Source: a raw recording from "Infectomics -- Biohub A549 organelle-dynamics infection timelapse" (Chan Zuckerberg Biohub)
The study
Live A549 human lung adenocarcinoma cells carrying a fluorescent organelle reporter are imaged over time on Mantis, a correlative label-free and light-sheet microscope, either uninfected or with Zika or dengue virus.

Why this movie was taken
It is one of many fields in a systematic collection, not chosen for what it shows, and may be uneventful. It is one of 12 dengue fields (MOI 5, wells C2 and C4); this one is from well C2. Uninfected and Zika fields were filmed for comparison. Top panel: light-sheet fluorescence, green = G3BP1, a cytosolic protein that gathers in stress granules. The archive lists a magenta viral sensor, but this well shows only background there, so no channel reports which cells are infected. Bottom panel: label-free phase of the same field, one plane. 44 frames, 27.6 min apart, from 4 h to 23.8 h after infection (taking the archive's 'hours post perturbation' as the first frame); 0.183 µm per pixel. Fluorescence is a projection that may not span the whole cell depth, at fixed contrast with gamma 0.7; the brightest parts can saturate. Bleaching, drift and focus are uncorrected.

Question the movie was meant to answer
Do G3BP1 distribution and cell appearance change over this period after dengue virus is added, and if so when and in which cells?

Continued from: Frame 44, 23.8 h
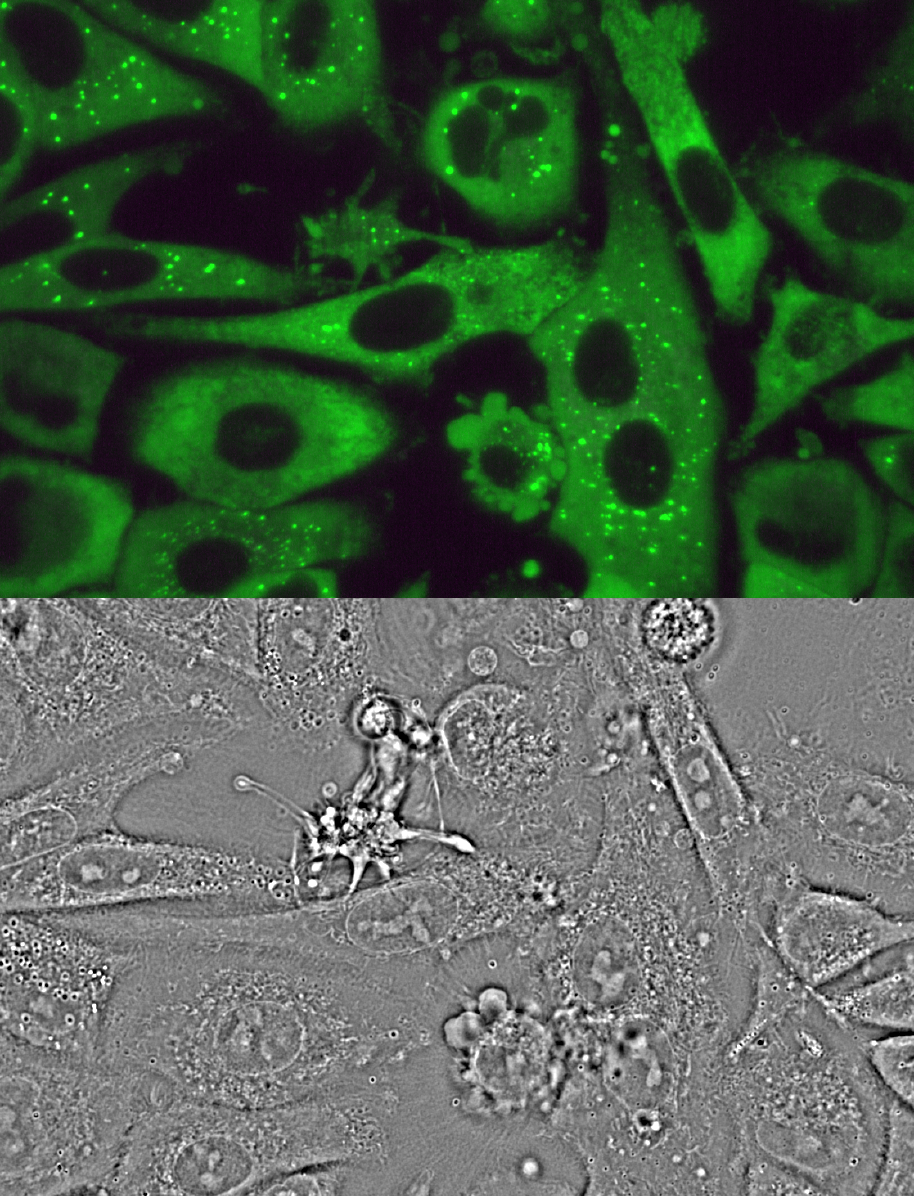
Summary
G3BP1 is dispersed in resting cytosol. When translation stalls, it binds released mRNA and condenses into stress granules, which normally dissolve as translation resumes. Until about 10 h these A549 cells moved, spread and crowded together with diffuse G3BP1. Granule candidates appeared in one lower-right cell at 10.4 h, then granules formed in the large binucleate cell by 10.9 h and the central cell by 11.4 h. Assembly usually took one 28-min interval. Several cells cleared and re-formed them: the binucleate cell (10.9–14 h, then from 18.7 h for five hours), the elongated cell (16.9–17.8 h, again by 19.2 h), the lens-shaped cell (17.8 h only, then 19.2–21.5 h) and the large-nucleus cell between these two (15.1–18.7 h, again from 22.4 h). Others, such as two upper-left cells, held them from about 16 h to the end. Four cells shrank and blebbed, as in apoptosis: the central cell (16.0 h), the second spindle cell (16.4 h), the elongated cell (22.0 h) and the binucleate cell's left neighbour (23.8 h). Their remains kept some G3BP1, so cytosol had not fully escaped. Dengue RNA activating PKR is a plausible but unproven driver.

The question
This movie answers partly. G3BP1 distribution clearly changes, from diffuse at 4.0 and 9.1 h to granules in individual cells from 10.4 h, in several at 14.6 h and in more by 20.1 and 23.8 h. Some cells, such as the droplet-rich cell at the left margin, stay diffuse. Appearance also changes: vacuoles form in the central cell from 11.8 h and blebbing deaths start at 16.0 h. In three uninfected fields filmed the same way, the sampled frames to 23.8 h show no granule-filled cell and no comparable blebbing collapse, and cells still divide; another field of this well and one of a second dengue well do show granules and blebbing deaths. Light or culture stress alone is therefore an unlikely cause, and exposure to dengue a likely one. The movie still cannot show which cells are infected, and focus shifts limit granule counts.

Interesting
First, granules recur asynchronously within single cells. This could reflect PKR–GADD34 feedback, as proposed for hepatitis C (PMC4996823). In A549 cells infected with dengue 4, eIF2α phosphorylation needs PKR and peaks at 24 h (PMC10653888), but dengue-infected Huh7 cells formed no detectable granules (PMC5225315), so the response here is not a given. I am confident of recurrence, less so of the mechanism. Adding a live translation reporter and a dengue RNA or NS3 reporter, with PKR or GADD34 knockout, would test it.

Second, all four dying cells had formed granules earlier, yet granule load at the time did not predict death. The spindle cell had only a few foci, gone before it collapsed; the left neighbour lost most of a large set about five hours before; the central and elongated cells' granules thinned first; and the binucleate cell survived long episodes. Death may follow accumulated stress or a separate pathway. Four deaths are too few to be sure; tracking many cells with a caspase reporter, with and without caspase inhibition or G3BP1/2 knockout, would test it.

Third, the central cell formed vacuoles after its granules; they shrank by 14.6 h, then roughly doubled in area before it collapsed. They may be swollen ER or endosomes, marking organelle damage from infection. The sequence is clear but seen in one cell; ER and endosome markers, with viral staining afterwards, would identify them.

